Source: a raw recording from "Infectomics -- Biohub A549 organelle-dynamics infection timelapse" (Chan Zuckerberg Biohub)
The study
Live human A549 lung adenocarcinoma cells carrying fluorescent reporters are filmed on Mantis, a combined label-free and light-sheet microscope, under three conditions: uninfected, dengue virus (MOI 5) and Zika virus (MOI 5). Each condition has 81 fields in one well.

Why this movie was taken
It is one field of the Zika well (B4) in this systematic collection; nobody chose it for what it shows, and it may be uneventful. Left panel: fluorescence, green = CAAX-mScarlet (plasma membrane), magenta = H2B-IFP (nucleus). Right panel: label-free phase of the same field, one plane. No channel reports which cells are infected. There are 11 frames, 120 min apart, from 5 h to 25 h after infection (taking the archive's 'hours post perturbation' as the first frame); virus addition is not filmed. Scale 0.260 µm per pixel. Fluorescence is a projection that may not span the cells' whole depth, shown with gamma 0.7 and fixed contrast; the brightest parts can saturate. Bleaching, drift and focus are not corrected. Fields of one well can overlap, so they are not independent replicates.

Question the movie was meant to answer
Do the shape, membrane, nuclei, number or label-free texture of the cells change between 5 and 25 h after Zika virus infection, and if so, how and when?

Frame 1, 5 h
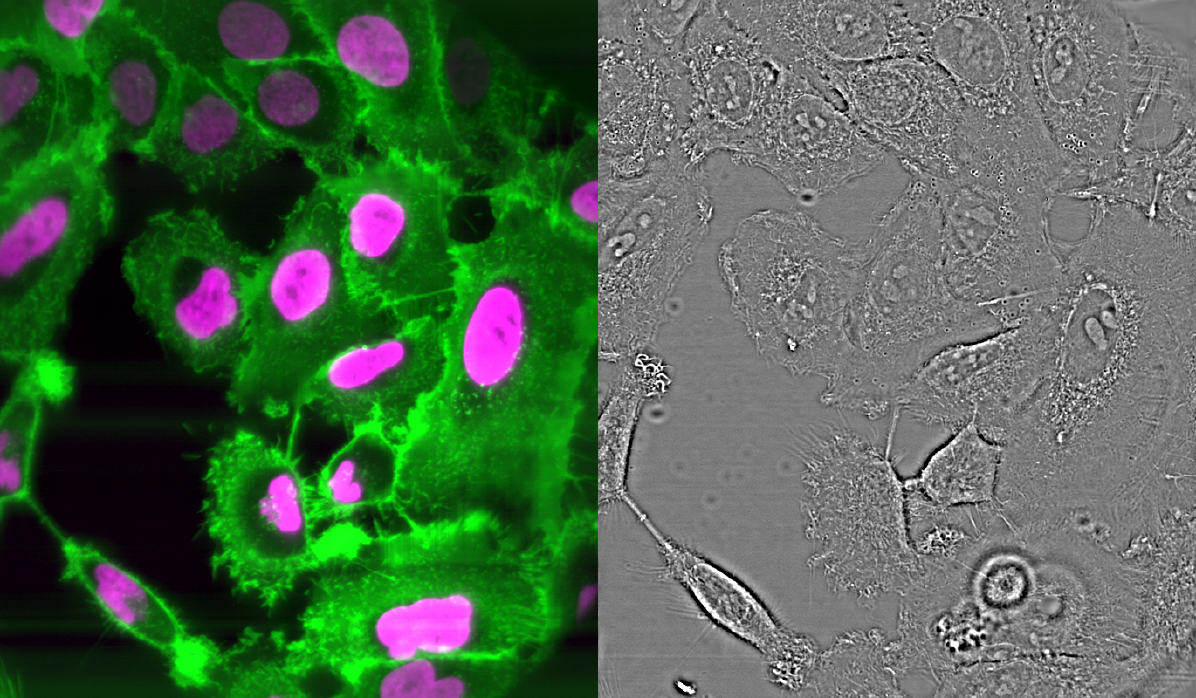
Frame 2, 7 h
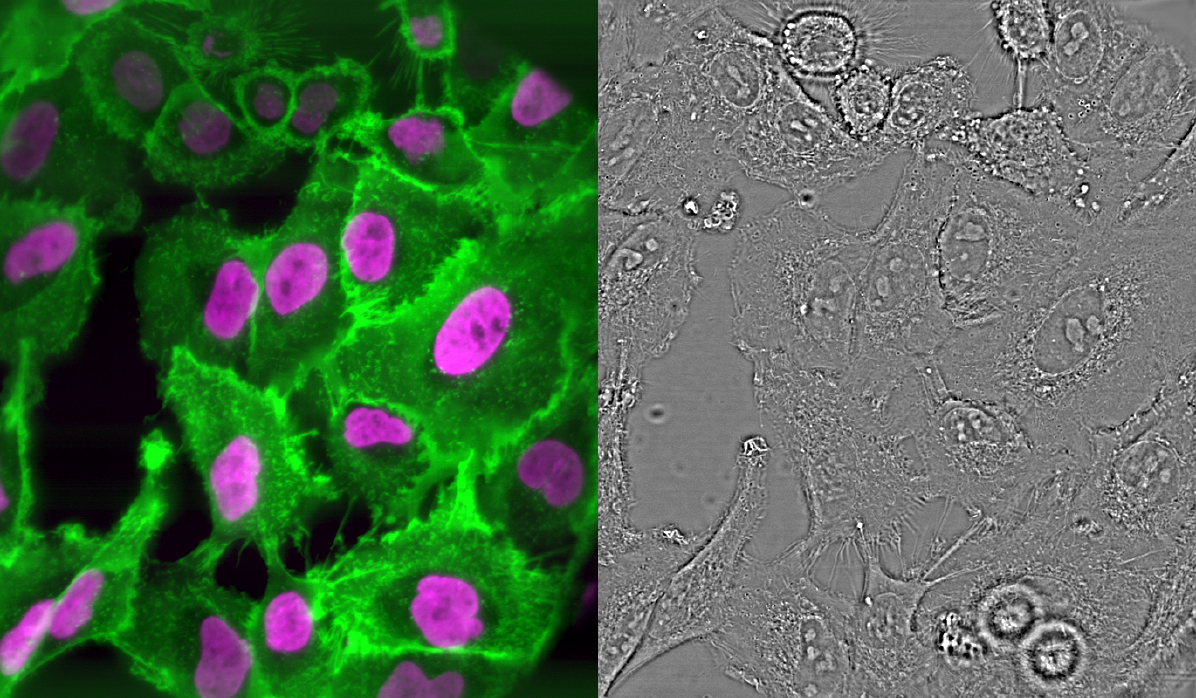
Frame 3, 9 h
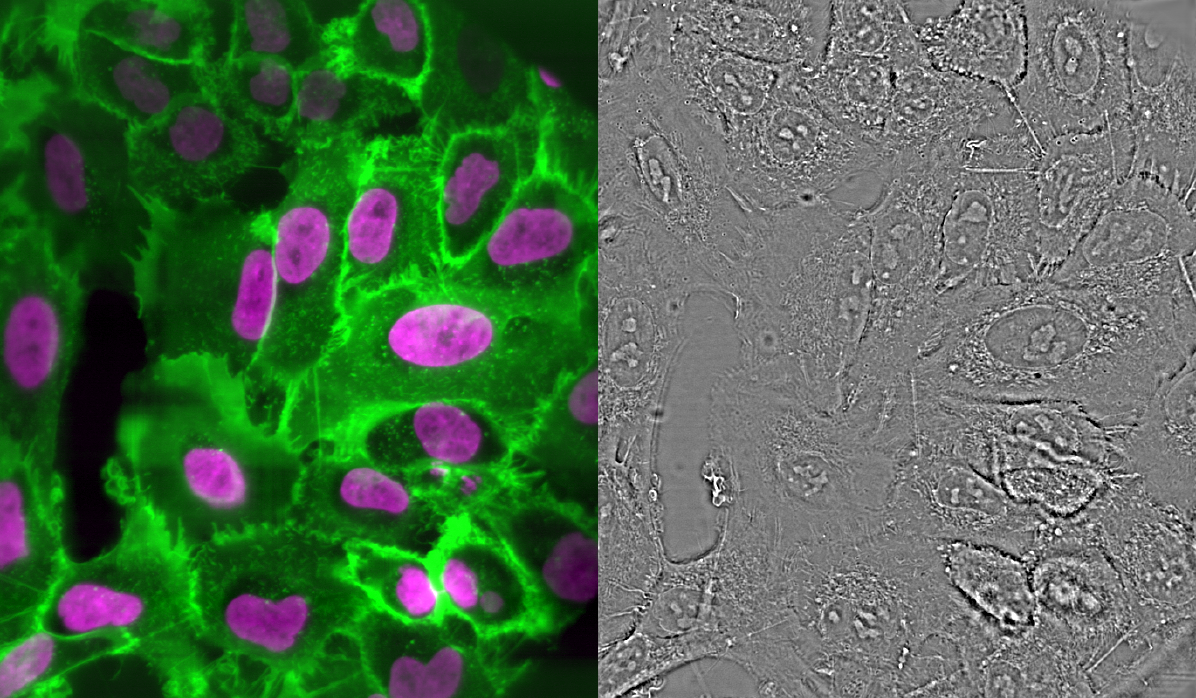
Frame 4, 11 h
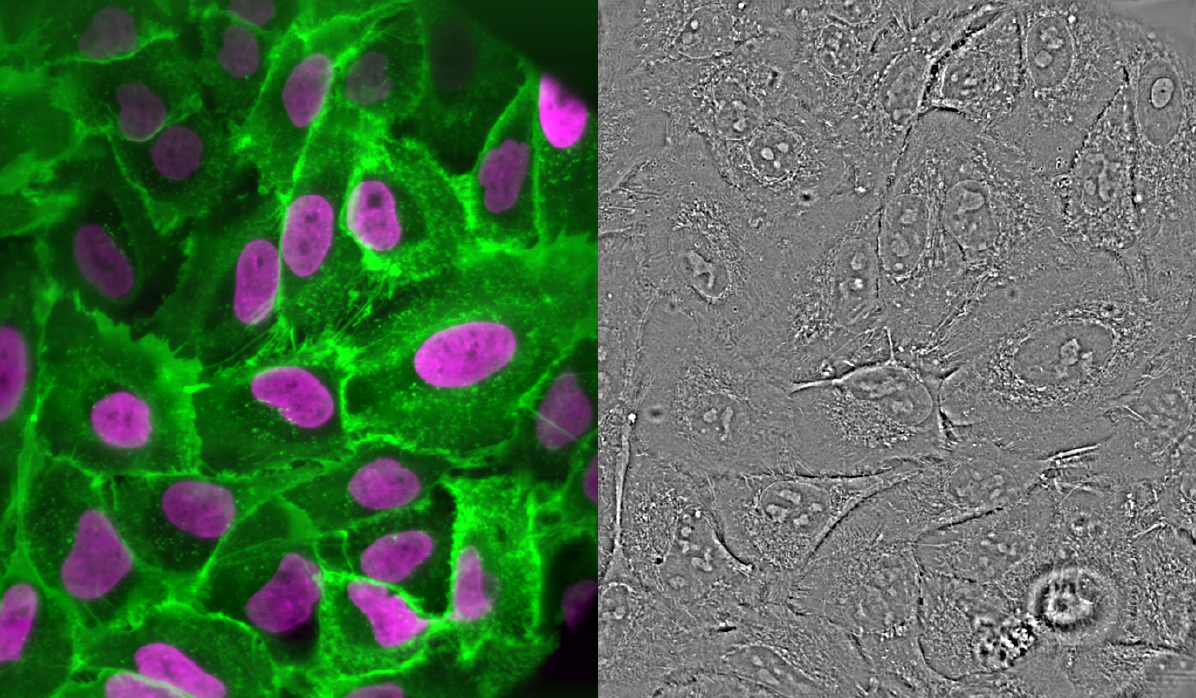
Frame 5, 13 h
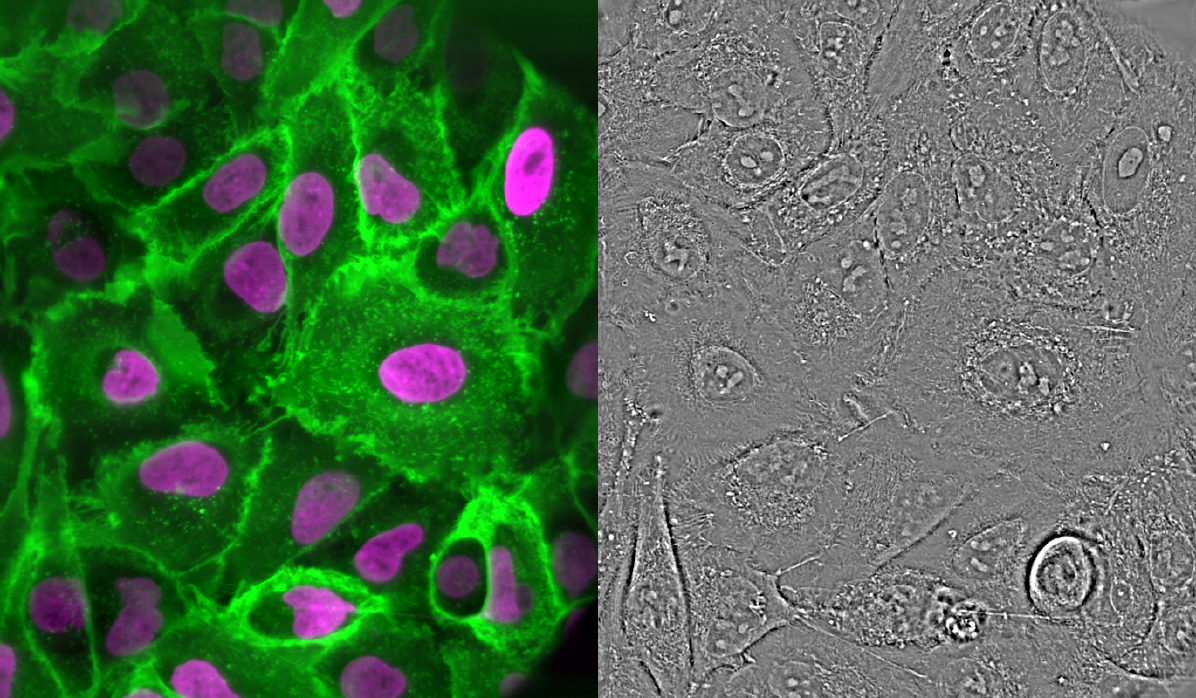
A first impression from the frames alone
A cell burdened with a round body and a debris clump divides badly, and its bridged sisters stay beside that cargo. Frames: at 5-7 h one or two round refractile bodies and a granular clump lie on the lower cell. By 9 h two compact nuclei sit at its site, and from 11 h they are joined by an H2B thread. One sister keeps a granular clump to 25 h, and a round structure lies beside the other at 11-13 h. Known: an internalised cell can block the host's cleavage and cause aneuploidy or binucleation. Inference: cargo on or in the parent may have disturbed its division, which would link the bridge, the micronucleus and the round structure in one history. The notes treat these separately. The bodies may only be perched, and continuity of the round body through 9 h is uncertain.

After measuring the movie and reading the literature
Bridged daughter cells beside round bodies: link unproven
In one Zika-well movie a tumour cell with a lumpy nucleus, overlain by round bodies and debris, gives two daughters tied by a thread of DNA, but nothing shows that the bodies were inside it or harmed its division, and a fainter DNA thread forms in one uninfected cell with no round body on it.

What would decide this could not be tested: whether the bodies lie inside or above the parent (no z-stack), how mitosis went (2 h frames), and whether body-bearing cells bridge more often (one case). The proposed cause is therefore untested, and the evidence at hand does not favour it.

What is seen: one cell with a large lobed nucleus at 5-7 h is replaced at 9 h by two compact nuclei holding about 85% of its H2B signal, while its bilobed neighbour stays. H2B tails face each other at 11 h, and a thread is detected in all seven frames from 13 to 25 h, linking both nuclei in six. This is a persistent chromatin bridge, 1 of 1.

Two round bodies and a granular clump overlie that parent. A membrane-edge test against 133 ordinary nuclei finds no enclosing edge in 3 of 4 early body views. The fourth, at 7 h, is ambiguous: it lies at the 75th percentile, where a dark membrane zone is centred on the nucleus rather than the body. The test has limited power, flagging the round cell at 13 h but not at 15 or 19 h. Out-of-focus rings favour bodies above the sheet, but enclosure is not excluded.

The round structure at 13 h has its own nucleus and keeps it, so it is a cell. Since neither body nor clump can be followed through 9 h, calling it the same object as at 7 h is inference.

In one of three uninfected fields, sisters born at about 9 h also share an H2B thread. It exceeds every null path at 13-19 h; 11, 21 and 23 h rest on the eye. No round body is seen on that parent, so neither such a body nor virus is required for a thread. The comparison is imperfect: the thread is fainter, a granular clump lies near a neighbouring gap, and the parent nucleus is not lobed. Two other Zika fields showed none.

Could the display make it? The thread appears in H2B, phase and membrane images, so it is not a projection artefact. The apparent overlap of bodies with the parent could be: projection of limited depth and one phase plane merge objects at different heights. Saturation affects H2B sums at 5 and 9 h.

Bridges and micronuclei after faulty mitosis are known (nearest opened, PMC2851613); enclosed cells accompanying abnormal cytokinesis are too (PMC9816111). What remains is one co-occurrence. The archive's 3D phase stack at 5-11 h is the next test.

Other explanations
(a) Mechanical effect of attached bodies or debris on division: about 13%. For: present at 5 and 7 h; clump near the bridge root from 11 h. Against: no dose, rate or timing evidence, n=1. (b) Body internalised in the parent impairs cleavage: about 7%. For: 7h_A not cleared by the CAAX test. Against: 3 of 4 views without an edge; two daughters with separate outlines at 9 h rather than a binucleate cell. (c) Zika infection: about 7%. Infection of this cell is unknown; 1 uninfected field of 3 has a thread and 0 of 2 other Zika fields. (d) Nuclei from another cell: about 3%. Against: position, H2B sum, persistence of the neighbour. Separate from cause: the 13 h round cell may be briefly inside the right sister (cell-in-cell) or wedged between sisters; the nuclei were already joined at 11 h.

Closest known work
Nearest opened: PMC2851613 (passages): live HeLa H2B-GFP, chromatin bridges and micronuclei after mitosis, raised by hydroxyurea. Same: bridge (and possible micronucleus) followed live. Differs: drug-treated, no overlying bodies. PMC9816111 (passages): cell-in-cell structures in dividing Pals1-mutant mouse progenitors accompany longer mitosis and abnormal cytokinesis, and it cites Krajcovic 2011, which I did not open. Same: proposed idea. Differs: enclosure is shown there, not here. PMC10322708 (passages): bridges and micronuclei are common in cancer. PMC5303270 (keyword search inside): Zika centriole and spindle-position defects; no match for bridge, micronucleus or A549. PMC5180086 and PMC10907354: abstracts only. Left as new: only a single unexplained co-occurrence of bridge and overlying bodies in A549.

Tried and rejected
Radial CAAX profiles first looked decisive; against 133 null nuclei they are not: 7h_A and 11 h sit inside the null range, and the test misses the later round cell at 15 and 19 h. Control thread by hand-drawn lines: failed at 13 h (null 51 above signal 14.7), 17 h (0.6) and 23 h (0.7, null 1.1), weak at 19 and 21 h; only 15 h was clean (11.6, background sd 0.4). Minimum-cost paths beat every null path at 13, 15, 17 and 19 h, equal the null maximum at 11 and 21 h, and fall below it at 23 h (3.28 against 3.57). Some main-movie nulls crossed nuclei. Clump tracking through 9 h failed. Phase registration was uninformative. H2B sum at 11 h was dropped because the left mask seems to include a neighbour.

